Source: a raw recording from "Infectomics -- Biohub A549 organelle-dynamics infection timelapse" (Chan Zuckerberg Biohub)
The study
The archive films live A549 human lung adenocarcinoma cells carrying fluorescent reporters, with or without flavivirus, on a light-sheet and label-free microscope, to follow organelles during infection. In this set, 16 fields are Zika-infected (well B2) and 4 are uninfected (well A2).

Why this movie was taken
It is one of the Zika fields (MOI 5), not chosen for its content and possibly uneventful. Left: fluorescence, green = SEC61B (endoplasmic reticulum), magenta = pAL17 (viral infection reporter). The archive labels the well G3BP1; SEC61B is inferred from the plate's name and the signal pattern. The record does not explain pAL17; from general knowledge, such sensors are anchored in the endoplasmic reticulum and change location when the viral protease cuts them. Right: label-free phase, same field, one plane. 67 frames, 30 min apart, 3 to 36 h after infection (taking 'hours post perturbation' as the first frame); 0.227 µm per pixel. Fluorescence is a projection that may not span the full cell depth, at gamma 0.7 and fixed contrast; bright parts can saturate. No bleaching, drift or focus correction. Fields of one well may overlap.

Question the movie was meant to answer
Do reporter distribution, endoplasmic reticulum and cell shape or number change over the recording, and if so when and in which cells?

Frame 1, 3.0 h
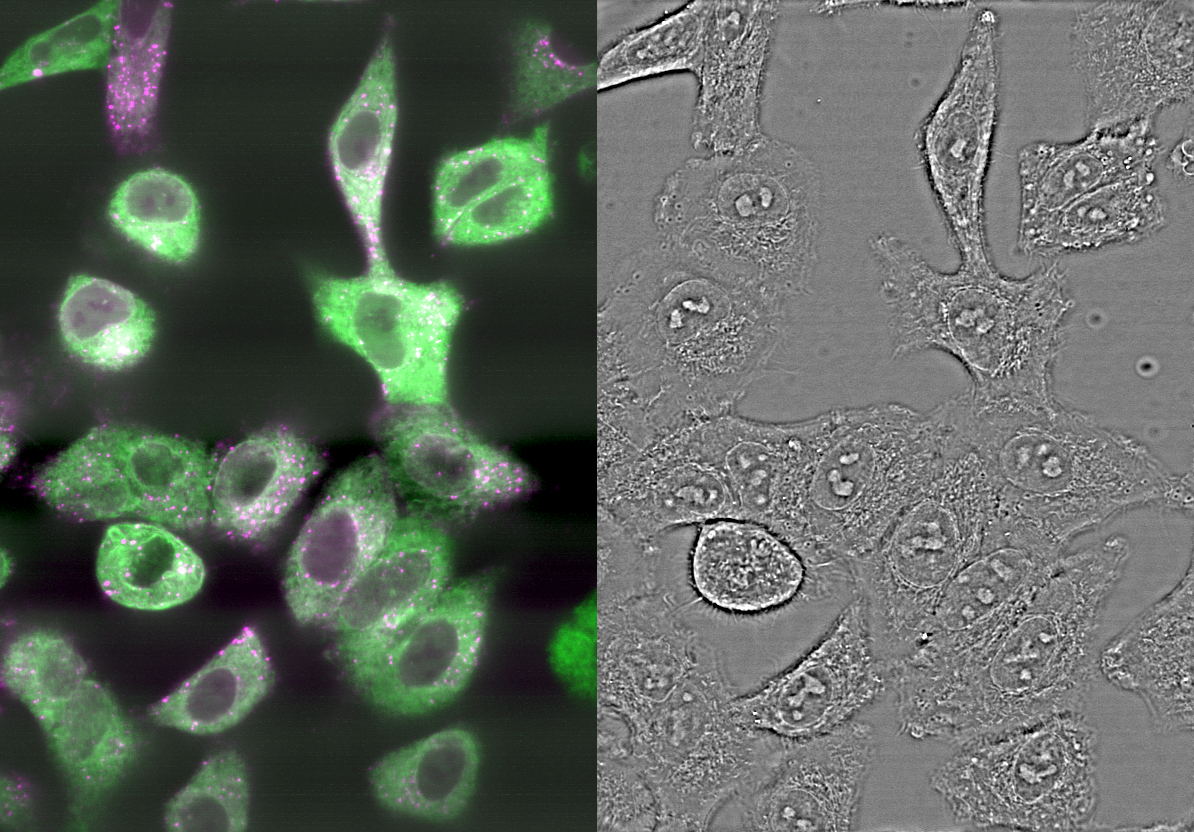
These A549 cells are lung epithelial cells, and the endoplasmic reticulum (ER) is where the infection will be played out. SEC61B belongs to the ER channel that threads new proteins into or through the membrane, so it traces both the cytoplasmic network and the nuclear envelope. Zika is known to enter by endocytosis, have its polyprotein made and cut at the ER, and fold that membrane into replication sites, usually clustered near the nucleus. pAL17 may be an ER-anchored protease sensor; in a published sensor of this kind, viral cleavage frees the fluorescent part to enter the nucleus (PMC9640912).

At 3 h most cells look healthy: they are spread, with distinct nuclei and prominent nucleoli in phase, and SEC61B fills the cytoplasm around darker nuclei without an obvious large perinuclear mass. Reporter levels vary widely between cells. pAL17 follows the ER network and the nuclear rim, as an uncut ER-anchored sensor should, and also marks bright cytoplasmic puncta, possibly endosomes, lysosomes or reporter aggregates. A few nuclei already carry faint diffuse pAL17; this early it is probably baseline leakage or out-of-focus signal, so only a later rise would suggest cleavage.

One cell below the central group is rounded, with fine retraction fibres and coarse, sheet-like SEC61B around a dark central region. It could be nearing or leaving division, or be stressed; its next behaviour should help decide.

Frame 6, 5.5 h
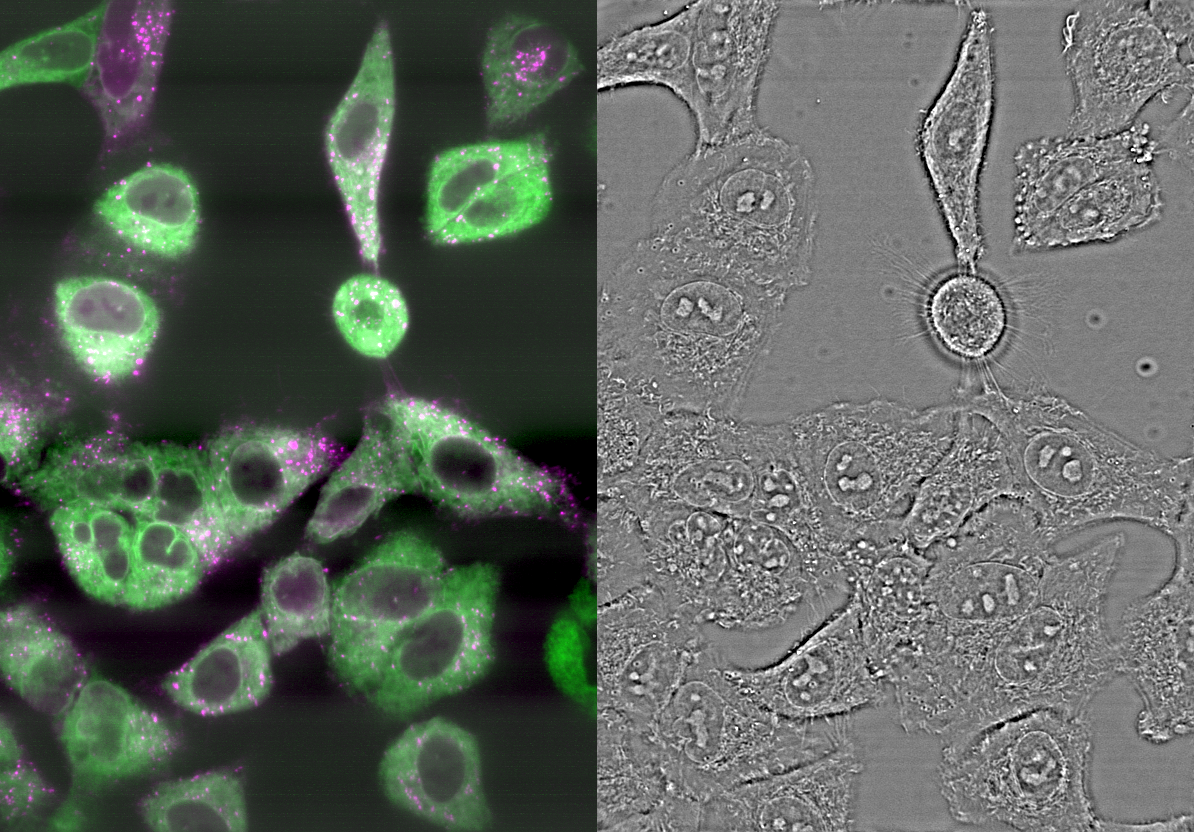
These A549 cells are still cycling, and this settles the earlier question: the rounded cell was in mitosis. It has split by 4.0 h, and its daughters flatten back among their neighbours. SEC61B-marked envelope then outlines several nuclear lobes or separate compartments in one daughter and a deep infolding in the other, still present at 5.5 h. Chromosome missegregation or uneven envelope reassembly could explain this; A549 cells are aneuploid, so Zika need not be the cause.

A central cell with nuclear pAL17 rounds up at 4.0 h, pinches in two at 4.5 h and separates by 5.0 h. Its nuclear signal disperses in mitosis, then returns clearly to the lower daughter's nucleus by 5.5 h and only weakly to the upper one's, as expected of a soluble pool re-imported once envelopes close, so not evidence of new cleavage. The bright cell below the spindle-shaped one has now rounded onto retraction fibres, probably entering mitosis.

Elsewhere there is no general nuclear shift of pAL17 and no clear perinuclear ER remodelling, so infection is not yet visible here.

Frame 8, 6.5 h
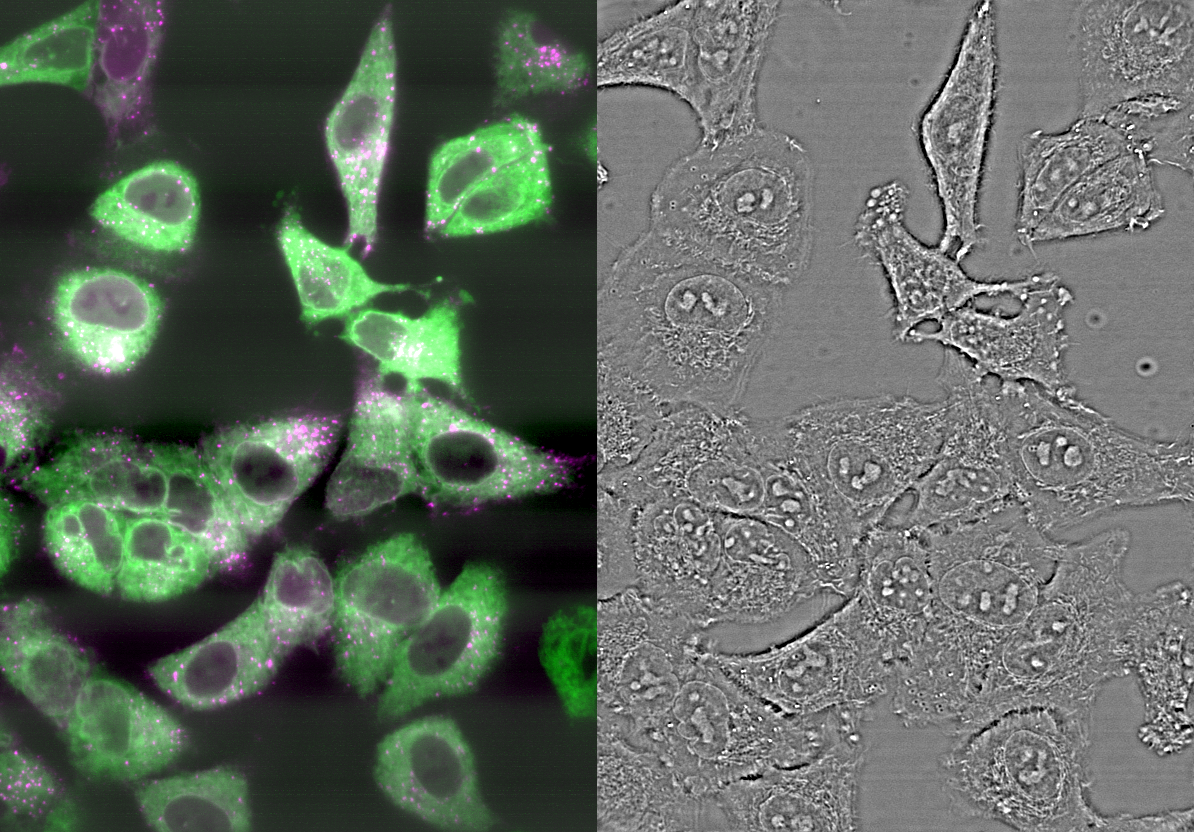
The rounded cell below the spindle-shaped one was indeed in mitosis: by 6.0 h it has become two compact daughters, and by 6.5 h both have flattened and put out protrusions, one with a blebbed, ruffled edge. Such quick respreading is typical once mitotic cortical tension relaxes and adhesions rebuild, probably along the retraction fibres left at rounding. SEC61B again outlines nuclei in both daughters, so ER membrane has re-enclosed the chromosomes. In the lower one, bright puncta gather with dense ER beside the nucleus. Endosomes and lysosomes commonly regroup near the centrosome after division, and the cell is still thick there, so this need not be a viral replication site.

The infolded nucleus from the earlier division now shows a small ring-like compartment at its edge, so its abnormal envelope is persisting rather than resolving.

pAL17 shows no clear new nuclear accumulation elsewhere, so completing division remains the main visible activity.

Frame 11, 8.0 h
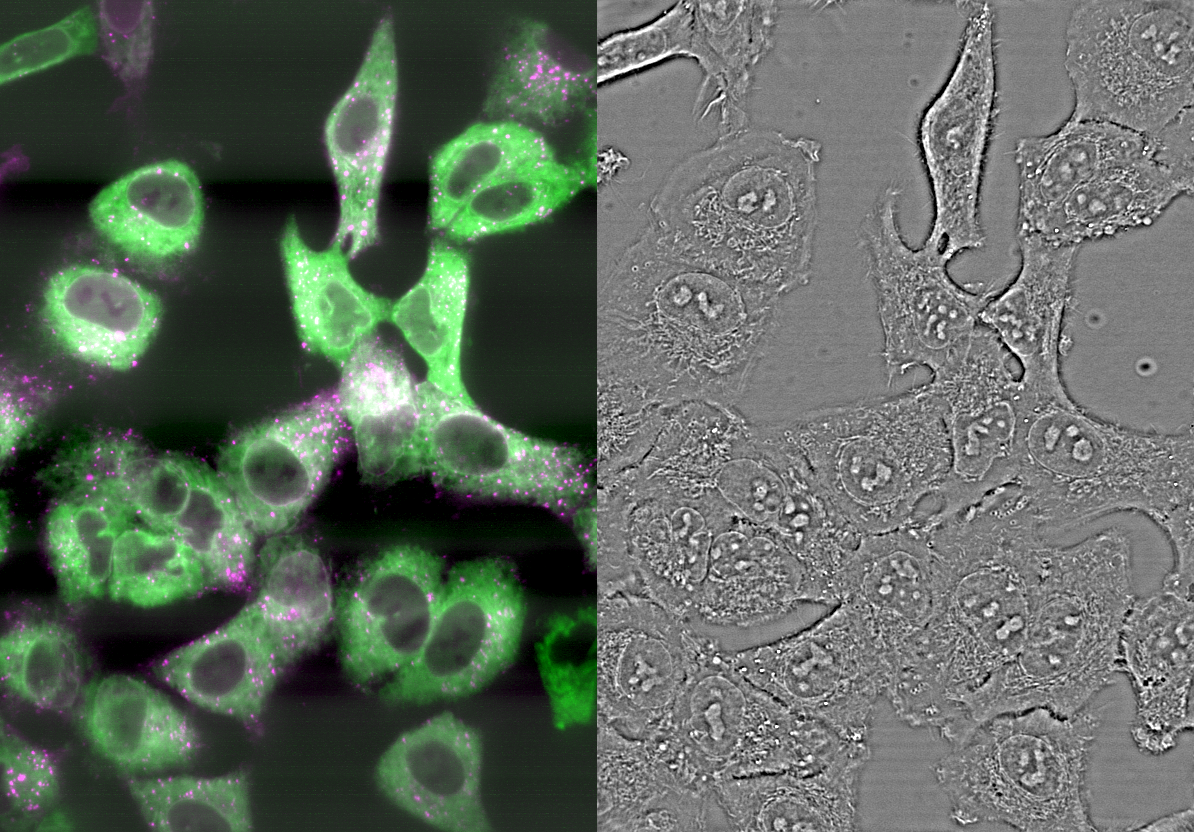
The two newest daughters are finishing their return to interphase, which weakens any viral reading of the lower one. Its bright puncta, gathered beside dense ER at 6.5 h, are scattered through the cytoplasm by 7.5 h, as expected if endosomes or lysosomes had only clustered transiently after division. It stretches until it reaches the paired cells above and the cell below, probably by adhesion-driven spreading. The sisters still touch at narrow tips; a lingering midbody or a new contact could explain this. SEC61B shows creases in both nuclear envelopes, perhaps from incomplete smoothing as the nuclei expand.

The pAL17-bearing cell just below is the one to watch; it is the upper daughter of the division at 4.5 h. ER and pAL17 concentrate together above its nucleus from 7.0 h and are dense by 8.0 h, while the nucleus folds and shifts. Early replication-site remodelling is possible, but the cell divided only about three hours ago and is shortening and crowded, so post-mitotic reorganisation or local thickening could do the same. Its nucleus shows no clear pAL17 rise beyond what the ER over it explains, nor do others, so cleavage remains unsupported.

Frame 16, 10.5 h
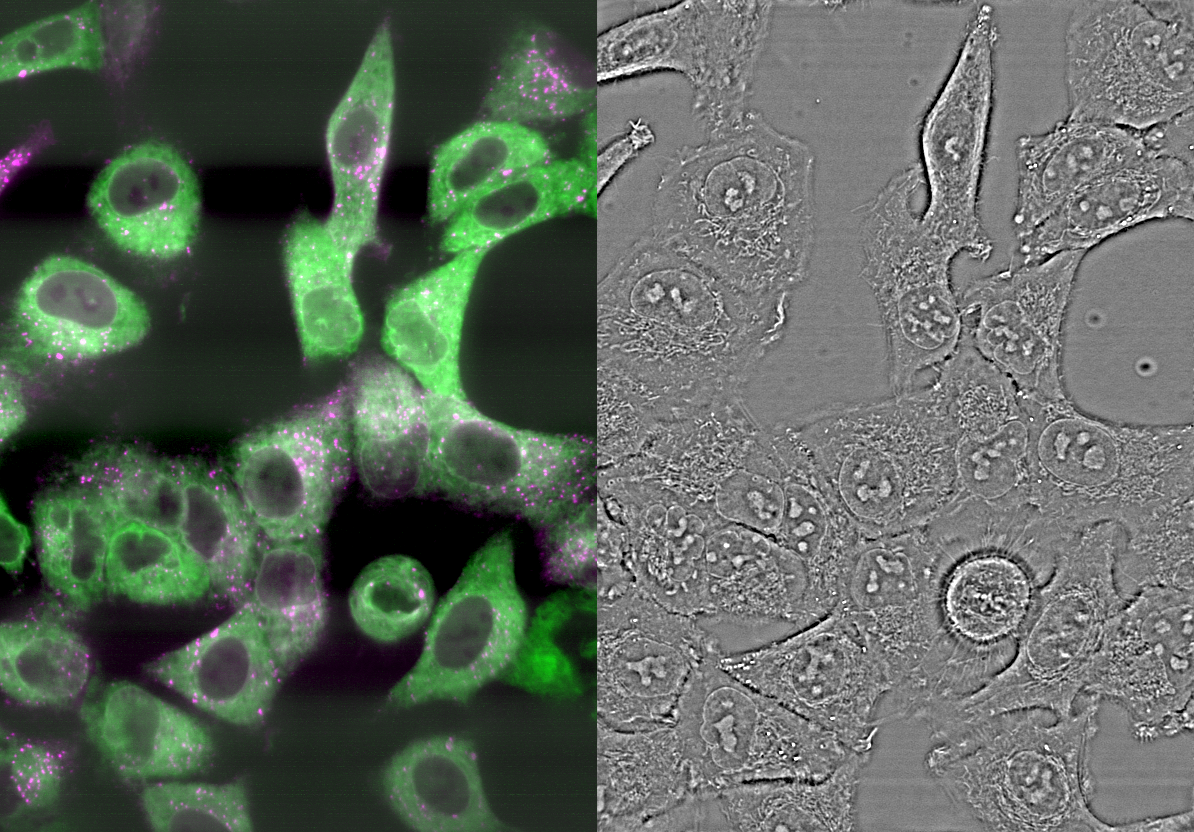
Another cell has entered mitosis, so infection has still not visibly stopped the cycle. In the left cell of the lower pair, SEC61B shows a nuclear indentation deepening by 9.0 h; in other cells, dynein pulls the envelope inward before it breaks down. By 9.5 h the smooth nuclear outline is gone, ER forms coarse strands and the cell narrows. It rounds onto retraction fibres by 10.0 h, and at 10.5 h ER still encircles a dark central region, probably chromosomes and spindle. It has not divided.

The pAL17-bearing cell I flagged now argues against early replication-site remodelling: its dense ER and pAL17 patch peaks at 8.0–8.5 h, then thins as the cell lengthens, favouring transient crowding or thickness. The earlier sisters draw apart, and the left one retracts its long protrusion and has a smoother nucleus.

The nucleus left of the mitotic cell, which took back most of the pAL17 pool after the 4.5 h division, looks relatively pAL17-rich from 8.5 h. Its pAL17 is in fact falling, to about half by 10.0 h, while the overlying ER signal falls faster, so this is not new cleavage. No general nuclear shift appears.

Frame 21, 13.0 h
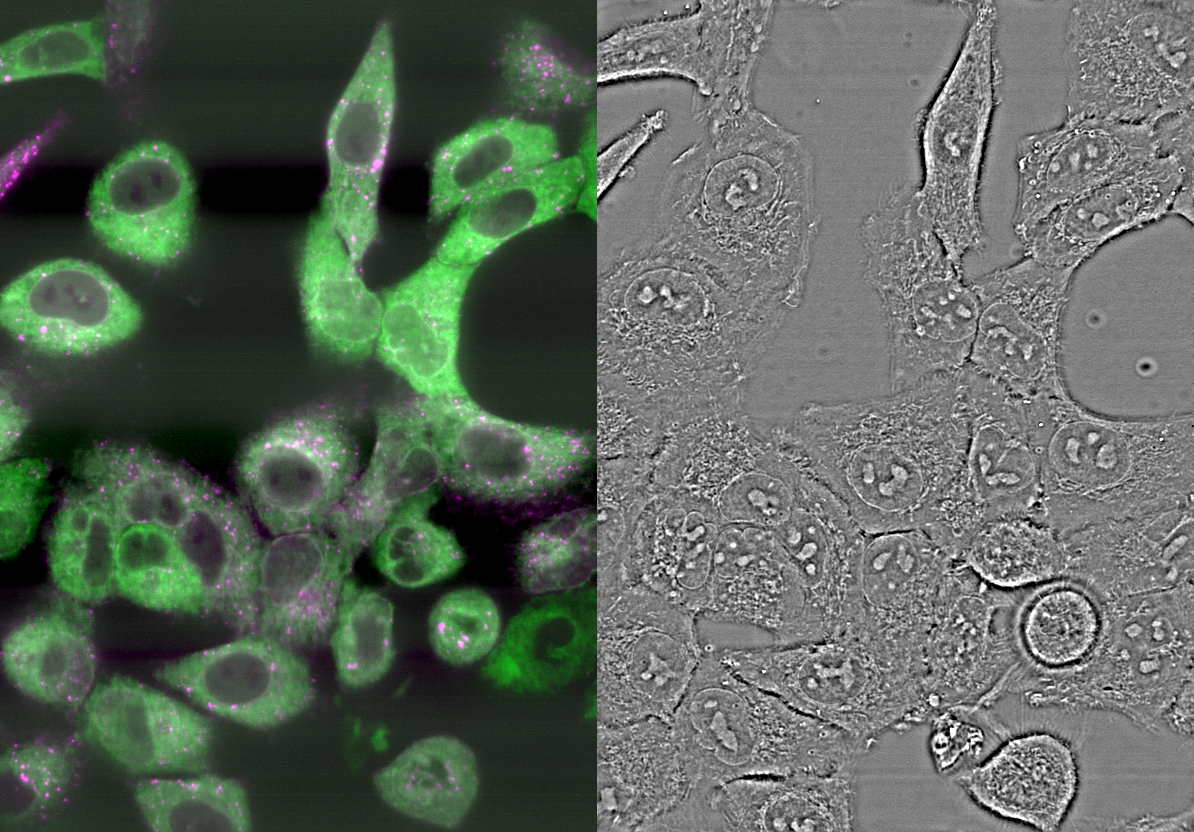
Two cells enter mitosis here and one completes it, so infection has still not visibly blocked division. The cell already rounded at 10.5 h shows a bar-like central zone at 11.0 h, probably aligned chromosomes. It elongates with blebbing ends by 12.0 h, as in anaphase or cytokinesis, and is two daughters by 12.5 h. Both respread by 13.0 h. SEC61B partitions the upper daughter's nucleus into lobes, perhaps from incomplete envelope fusion, while the lower nucleus looks smoother.

Its right neighbour loses its nuclear outline by 11.5 h, rounds by 12.0 h and has not divided. Its pAL17 puncta gather around the central zone, consistent with vesicles collecting near spindle poles. Near the bottom, another cell contracts between 12.5 and 13.0 h and loses its smooth envelope, probably entering mitosis. SEC61B-positive fragments beside it may be torn from a retracting protrusion, or come from another cell.

The cell left of the one flagged earlier has denser perinuclear ER and pAL17 from 12.0 h, but compaction could explain it. No clear new nuclear pAL17 accumulation appears.

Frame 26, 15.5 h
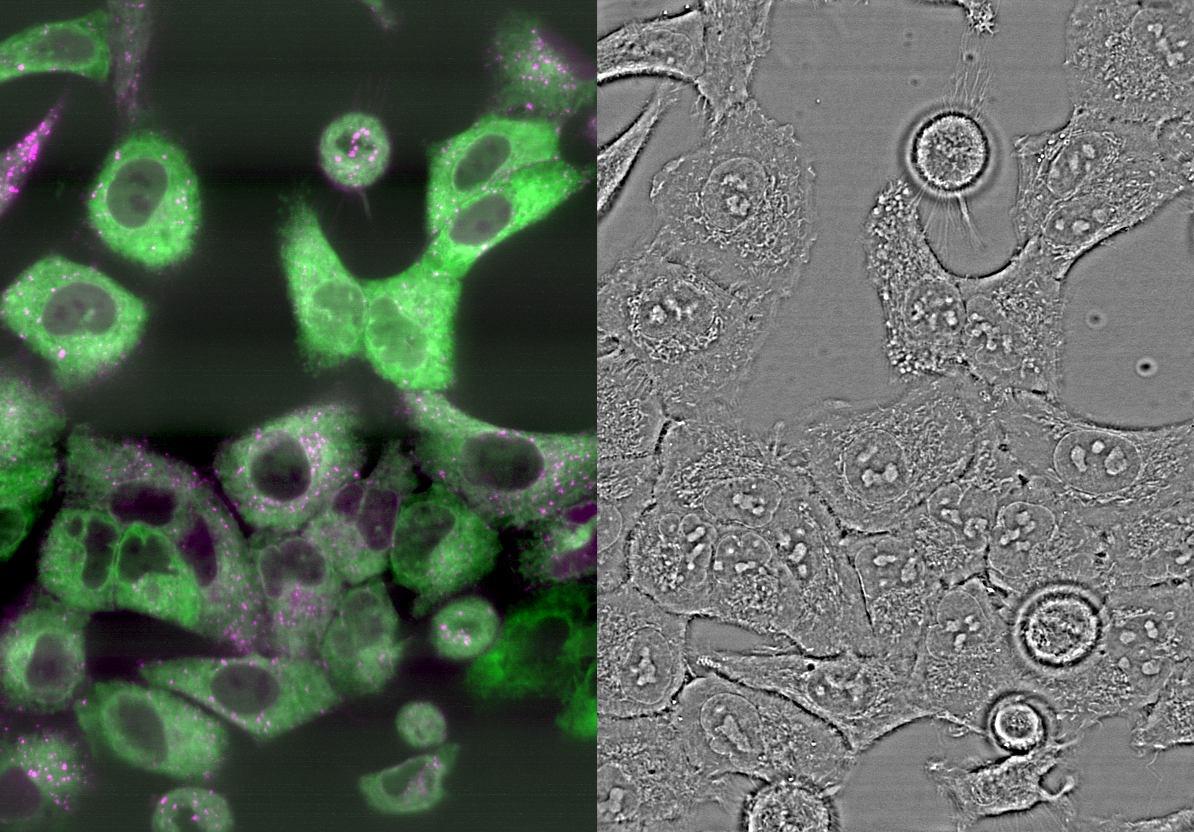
Mitosis continues, but its timing now differs sharply between cells. The bottom cell is fully rounded by 13.5 h and is two daughters by 15.0 h; one is flattening by 15.5 h while its sister stays round. The spindle-shaped cell gathers pAL17 puncta beside its nucleus at 14.0 h, probably around centrosomes, then shortens and rounds onto retraction fibres by 15.0 h. A cell at the bottom edge rounds too.

By contrast, the cell rounded since 12.0 h is still undivided after 3.5 h, despite a transient central bar at 14.0–14.5 h. Its spindle checkpoint may be holding it; aneuploidy, light stress or infection could be responsible.

The upper daughter's nuclear partitions largely resolve by 14.0 h, favouring transient envelope folds over lasting separate lobes. The left cell of the upper pair grows coarsely granular in phase from 15.0 h, perhaps through blebbing or vacuolation. Several central nuclei look pAL17-rich, including one folded by SEC61B-marked envelope, but in the elongated nucleus beside the lobed pair pAL17 itself does not rise; only the overlying ER dims. The first candidate for cleavage is instead the lower cell of the upper-right pair: its nuclear pAL17 climbs by about 80% from 13.0 to 15.5 h, while SEC61B over it climbs by about 40%. Thickness may contribute, so cleavage remains unproven.

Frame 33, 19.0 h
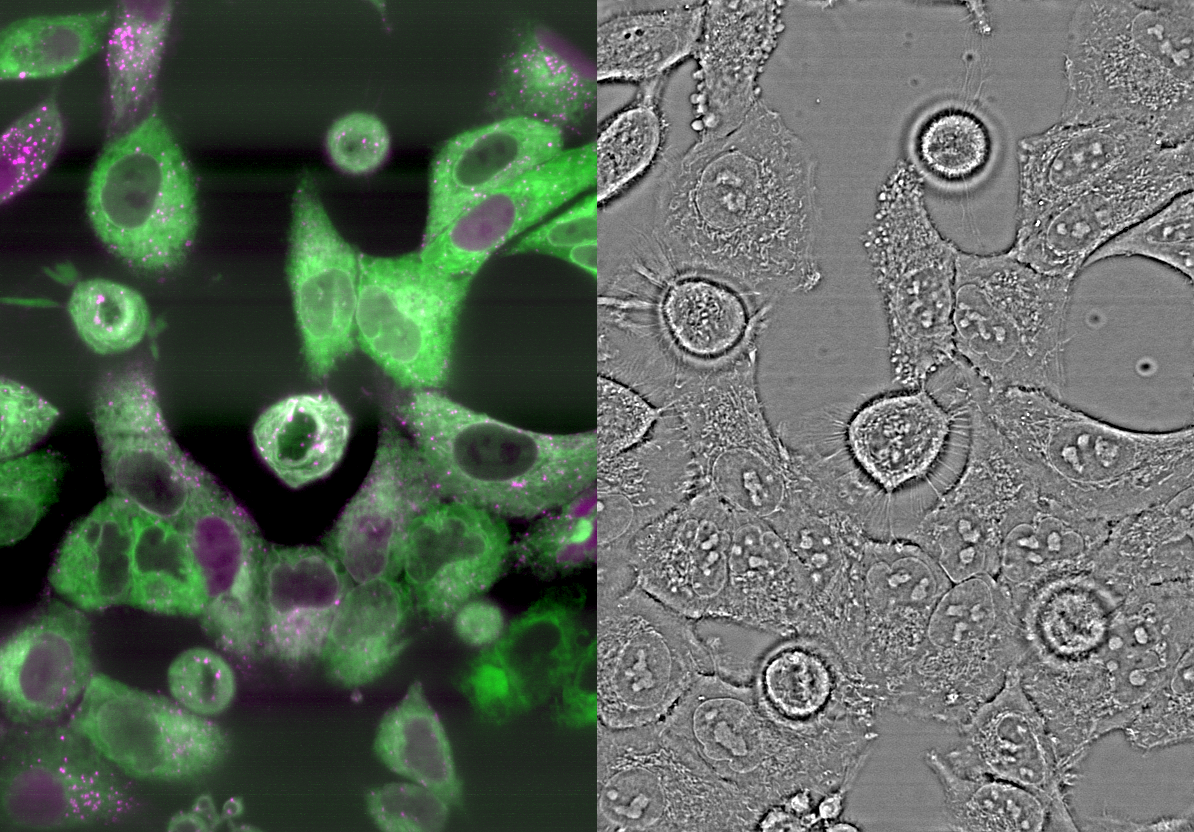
PAL17 now accumulates convincingly in interphase nuclei, a plausible sign of viral protease activity. The lower cell of the upper-right pair, rising since about 14.5 h, leads: by 18.5 h its nuclear signal is about 2.7 times its 13 h level, and SEC61B over it is steady from 16.0 h, so thinning of ER cannot explain the gain. The elongated nucleus beside the lobed pair follows from about 16.5 h and has roughly doubled by 19.0 h. Cleavage is probable, though unproven because the sensor's design is unknown.

ER remodelling is also becoming visible. A lacy cell near the right edge, with almost no pAL17, gathers SEC61B into a compact ball by about 17 h, so ER can condense where the sensor is too weak to report. At the right edge itself, a folded, pAL17-rich nucleus lies against a bright ER patch from 16.0 h. SEC61B thickens beside the elongated nucleus from 18.0 h, possibly the same process or compaction.

Cells still enter mitosis. The bottom cell's daughters have both respread, but the left cell rounds by 17.0 h, the spindle-shaped lower cell by 17.5 h with a metaphase-like bar at 18.0 h, and the central cell by 19.0 h; none of these has divided yet. Of the earlier arrests, one has lasted about 7 h and the upper one 4 h, suggesting a sustained checkpoint, from infection, aneuploidy or light stress. The rounded bottom-edge cell breaks into blebs by 18.0 h, which could be late mitosis or apoptosis.

